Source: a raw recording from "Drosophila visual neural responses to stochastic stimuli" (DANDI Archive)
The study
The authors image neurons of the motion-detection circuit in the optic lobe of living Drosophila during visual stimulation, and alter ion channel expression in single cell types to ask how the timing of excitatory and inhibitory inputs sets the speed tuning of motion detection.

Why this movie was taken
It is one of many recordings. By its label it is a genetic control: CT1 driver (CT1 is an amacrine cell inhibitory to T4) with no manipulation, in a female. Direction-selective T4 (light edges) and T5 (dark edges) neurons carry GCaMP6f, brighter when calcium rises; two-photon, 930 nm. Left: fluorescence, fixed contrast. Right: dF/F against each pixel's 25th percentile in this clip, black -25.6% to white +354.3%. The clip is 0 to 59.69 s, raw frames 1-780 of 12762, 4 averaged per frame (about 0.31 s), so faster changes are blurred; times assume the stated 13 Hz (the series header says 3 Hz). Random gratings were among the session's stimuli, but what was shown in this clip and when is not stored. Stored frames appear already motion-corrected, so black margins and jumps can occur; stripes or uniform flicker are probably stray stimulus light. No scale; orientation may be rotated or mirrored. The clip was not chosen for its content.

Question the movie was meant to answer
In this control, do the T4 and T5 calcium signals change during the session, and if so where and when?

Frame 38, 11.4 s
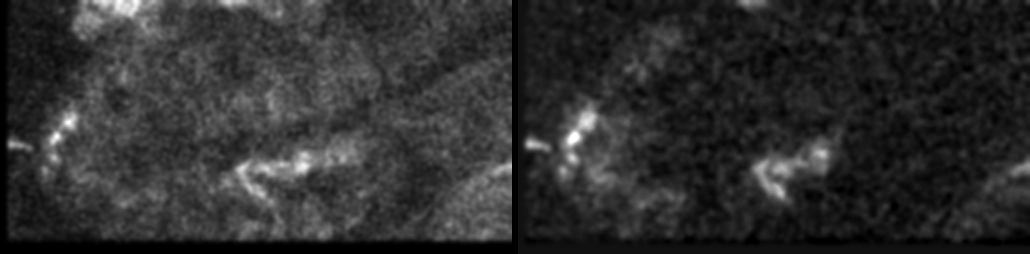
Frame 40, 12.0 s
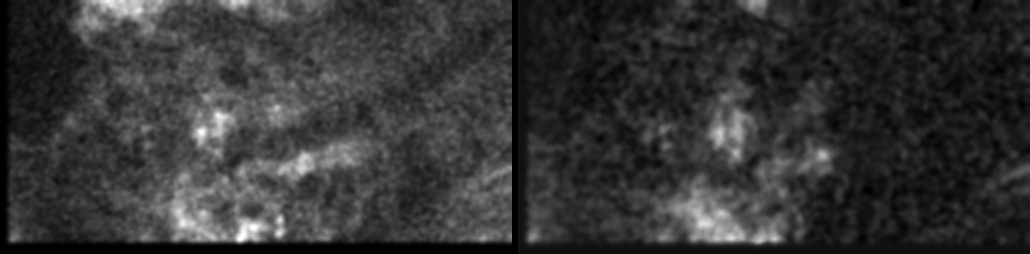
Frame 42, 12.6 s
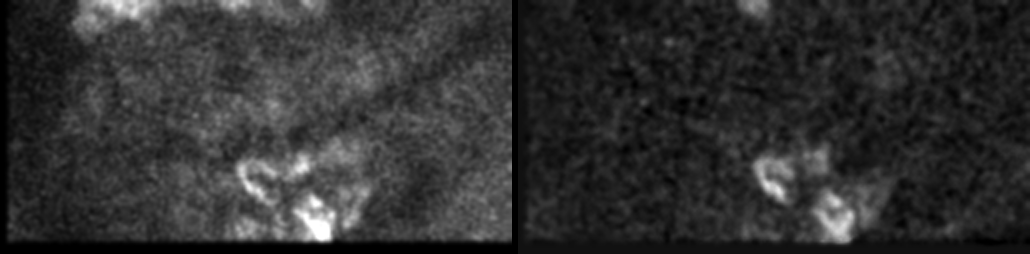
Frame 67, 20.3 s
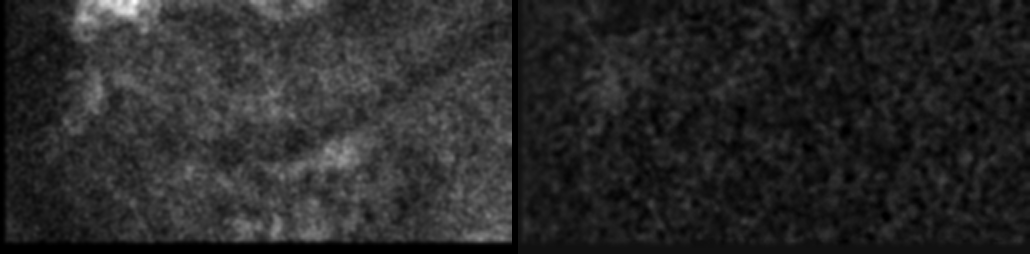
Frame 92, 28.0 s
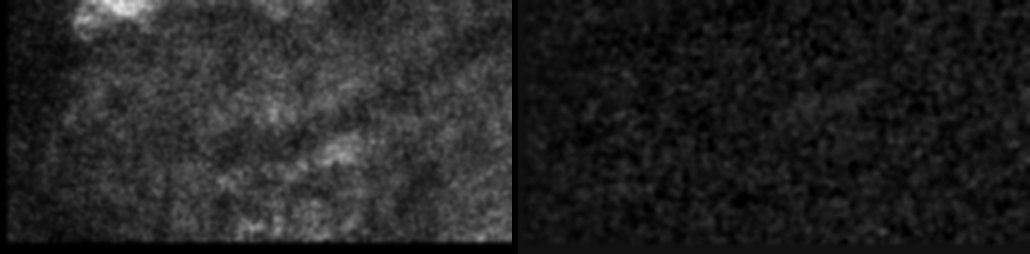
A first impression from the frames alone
The same terminals turn off fast after one sweep direction and slowly after the other. Seen: at 11.4 s the string is among the strongest signals, and one frame later it has lost more than half. At 35.7 s it peaks near 350% dF/F, falls to about half by 36.3 s, is weak at 37.2 s and reaches baseline only near 38.5 s. Known: GCaMP decay should not depend on stimulus direction, although a larger peak can outlast a smaller one. Inference: indicator kinetics alone do not explain the difference, because the string could fall faster at 11.7 s. The cells may keep drive when the feature stops or lingers in their receptive fields. Alternatively, inhibition that cuts the response short may arrive in one direction and be late or missing in the other. The second option bears on this study's theme of excitation and inhibition timing. The far border, last in the 11 s sweep, does not linger, so ending a sweep is not enough to cause a tail.

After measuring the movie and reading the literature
Same bright spots fade fast once, slowly another time
In one fly, a row of bright spots in the visual system faded about two to three times more slowly after the second of two oppositely running waves of activity (one wave each way; the three brightest peak-matched spots agree), but only 1 of 4 other usable flies repeated this, through damaged frames, and the cause is untested.

What cannot be tested comes first. No stimulus log or unaveraged trace is available here, the clip holds one wave in each direction, and the source paper could not be opened. Cause is therefore untested, and the repeat test went mostly against the finding: 1 of 4 usable other flies shows it, with motion-damaged frames at its peak; one has unchanged half-fall but slightly longer tails, one shows no change and one the opposite.

T4 and T5 are the first direction-selective cells of the fly's motion pathway. In this control fly a string of puncta at the left neuropil margin was active in two waves crossing the image in opposite directions, near 11.4 s (A) and 35.7 s (B). The three brightest puncta had matched peaks (ratio 0.9-1.2), and all three fell more slowly in B: half-fall 0.24-0.26 s against 0.49-0.66 s. One dimmer punctum agrees, one unmatched punctum changes little and another not at all. Over the unselected left margin, 77% of 395 amplitude-matched blocks were slower in B. The tail lasts about 2.5 s above noise.

Averaging four raw frames can by itself spread half-fall from 0.25 to 0.51 s at one decay constant, which covers one of the three puncta, but not the other two or the long tails. The main movie has no damaged frames. Axial drift and the choice of excerpt cannot be excluded as contributors; the excerpt does limit the count to one wave each way.

The first reader's point that indicator kinetics alone are insufficient is supported: the same place falls fast from an equal peak. But the effect is local. Only the last places to peak in B linger, and a larger patch, the branched cluster, does the reverse. So it is not a rule about direction.

My preferred account, at less than even odds, is stimulus geometry: in B the feature slows or ends over these receptive fields, while in A it passes. The activity front does slow at the end of B, but partly because the tissue ends there, and the far border does not linger at the end of A.

Inhibition cutting responses short remains possible. T5 recordings show leading-side plateaus, trailing-side fast decay and equal leading-side responses to both directions (PMC6917495). That would make this an instance of known physiology; what is left as new is one uncontrolled calcium example. Equal peaks for opposite motion also suggest mixed cells within pixels, so 'same terminals' means same place, not same cell.

Repeated sweeps at 13 Hz, aligned to the log, would settle it.

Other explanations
(1) Inhibition truncating the response in one direction and late or absent in the other (first reader): about 0.12 as main cause. For: T5 recordings show leading-side plateaus and trailing-side fast decay from slow inhibition (PMC6917495). Against: not seen over most of the field; larger mirror patch; 1 of 4 flies. Untested: single-cell identity, CT1 manipulation. It can coexist with the best explanation if the feature stops on the leading side.
(2) Different cells in the same pixels (subtypes, T4 vs T5, dendrites vs axons), with A and B possibly of different polarity: about 0.25. For: equal peaks for opposite waves are unexpected of one direction-selective axon. Against: pattern correlation 0.87, which shows the same places only.
(3) Another stimulus element during B's tail: about 0.08; the cluster's second peak in A shows that this clip can contain more than one element per event.
(4) Activation order within an ROI: contributes (54,157 plateaus in B), but single puncta also fall slowly.
(5) Peak size or indicator saturation: under 0.05 for matched puncta; may matter for the process.
(6) Motion, axial focus, display or averaging: about 0.05. Four-frame averaging alone lets tau 0.33 s give a half-fall of 0.25-0.51 s, which covers punctum (70,121) at 0.49 s but not 0.64-0.66 s or the late tails.

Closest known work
Nearest, passages opened: PMC6917495, whole-cell T5. Same: decay depends on which side of the receptive field is stimulated; plateau on the leading side, fast decay on the trailing side; equal maximal responses in both directions on the leading side. Differs: voltage, single cells, flashed bars. Left as new here: only an uncontrolled calcium example, same place, opposite waves, matched peak, different off-time.
PMC5582866 (passages opened): T4/T5 calcium, preferred enhancement and null suppression; peaks, not off-kinetics.
PMC13211874 (passages opened): C2/C3 feedback inhibition restrains T4 flash responses and C2 sharpens Mi1 timing; no comparison of opposite sweeps at one site in the passages read.
PMC8371135 (passages opened): CT1 and Tm inputs to T5 with offset ON fields; inputs, not T4/T5 off-kinetics.

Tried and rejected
My first draft said 'four times more slowly'; that came from a patch selected for a large difference and is withdrawn for two to three times (puncta). It also counted 2 of 5 other movies; the half-fall test removed rec_15983081. A first threshold mask was too large (6443 px) and was dropped. Rejected: display saturation, peak size (puncta), whole-field slowing in B (median tail 1.36 vs 1.46 in A), 'every sweep end lingers'. Averaging phase was simulated: it explains at most part of one punctum's difference. Other events: at 23.7 s the string is weak (amp 68) and fast (+1 = 0.35); at 58.5 s weak (94) and broad; both too small to count. Negative tails at the right of rec_15983404 B come from damaged frames.

